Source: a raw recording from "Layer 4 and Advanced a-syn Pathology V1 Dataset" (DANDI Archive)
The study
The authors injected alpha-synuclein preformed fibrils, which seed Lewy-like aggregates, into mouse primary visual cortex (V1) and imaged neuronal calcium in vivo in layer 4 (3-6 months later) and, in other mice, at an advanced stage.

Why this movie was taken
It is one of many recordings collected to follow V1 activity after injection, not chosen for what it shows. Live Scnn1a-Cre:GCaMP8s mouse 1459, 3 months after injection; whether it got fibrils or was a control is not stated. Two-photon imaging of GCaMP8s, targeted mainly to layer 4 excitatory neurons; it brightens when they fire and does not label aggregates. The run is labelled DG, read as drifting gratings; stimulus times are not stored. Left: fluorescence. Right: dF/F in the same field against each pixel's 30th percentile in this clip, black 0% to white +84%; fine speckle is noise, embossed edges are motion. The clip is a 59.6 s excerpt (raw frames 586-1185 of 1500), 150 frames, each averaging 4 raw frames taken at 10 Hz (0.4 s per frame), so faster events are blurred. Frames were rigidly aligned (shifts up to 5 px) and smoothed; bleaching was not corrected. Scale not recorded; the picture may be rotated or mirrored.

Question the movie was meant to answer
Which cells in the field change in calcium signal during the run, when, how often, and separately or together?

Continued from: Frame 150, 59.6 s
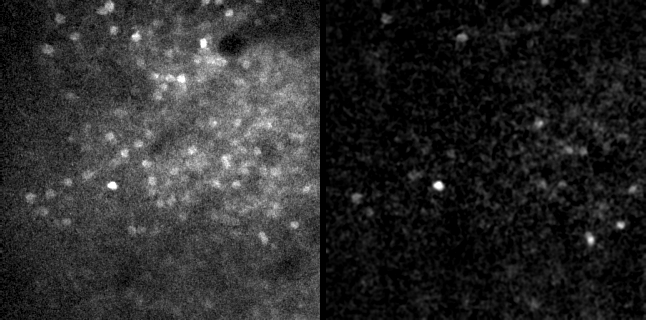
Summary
Excitatory neurons, mainly in V1 layer 4, fire sparsely, and the active set keeps changing. Spiking lets calcium into the soma, where GCaMP8s binds it; as firing slows, calcium is cleared and the signal falls. At 0.0 s four somata dominate. The strongest stays active to about 10.4 s and is close to baseline by 12.4 s. A cell between the cluster and the upper edge stays high from 13.6 to 17.6 s. After a lull near 20 s, a vessel-side cell jumps at 22.0 s and an upper-edge soma at 24.0 s, and a mixed group becomes active around 28.8 s. The broadest event comes at 44-46 s: many cells rise within about a second of each other and the field brightens by about 15%, while the brain moves. Near 50 s the four opening somata fire again together, and one cell left of the streak then stays at 64-83% dF/F from 55.2 s to the end. Field-wide dimming, deepest at 35-36 and 51-53 s, leaves the somata's pattern unchanged, so it reflects neuropil signal or overall brightness rather than focus, and not network silence.

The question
Partly answered. Dozens of somata change, mostly at staggered times. About half of the 60 clearest cells fire in two or more episodes: the opening strongest cell at 0-11, 30 and 49-54 s, the isolated upper neuron at 26.0, 35.2 and 42.4 s, and the streak-end soma at 22, 42.4 and 45.2 s. Two different cells lie near the vessel, one active at 22-26 and 40.4 s (and, in the same bright profile, 45.2 s), the other at 11-15 and 44.4-47 s. Several cells overlap, notably at 28.8, 44-46 and 50 s, but 0.4 s averaging cannot show synchrony. Exact counts need segmented cells. Movement confuses weak changes, most at 6.4, 27-28 and 44-47 s. Stimulus responses and synuclein effects are not answered.

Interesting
1. The same set can come back. The four somata bright at 0.0 s are active again at 49-51 s, a resemblance that arose in 0.2% of trials when each cell's trace was shifted in time at random, though the windows were chosen after viewing. The well-separated pair, despite a brief exchange at 4.8-6.0 s, rises and falls together over the minute (r = 0.79). A repeated grating or a recurring network state could explain this. Stimulus times and the rest of the run would test it.

2. Episode length varies widely, even in one cell. The cell left of the streak peaks at 38.8 s for under 3 s above half-height, then stays high for over 4 s at the end; the streak-end soma lasts about 2 s at 45 s. Stimulus drive, behavioural state or altered excitability could contribute. I am confident of the difference, not its cause. Repeated trials with running and pupil records could separate these. In mouse layer 2/3 nine months after striatal fibril injection, spontaneous activity and synchrony were raised (PMC8643497), but this animal's treatment is unknown.

3. The field-wide swings may be neuropil activity. Diffuse signal changes more than soma contrast, and similar swings appear in another run of this mouse and in another mouse. In layer 2/3 of mouse V1, neuropil responds reliably to gratings and varies coherently over at least 200 µm (PMC5519560). Laser or detector drift remains possible; stimulus timing, a running record and a reference fluorophore would decide.

4. Some cluster somata are bright at rest yet often near baseline in dF/F. High expression or raised resting calcium could explain this. I am moderately sure of the pattern; a co-expressed reference fluorophore, lifetime imaging and later phospho-synuclein staining could test it.

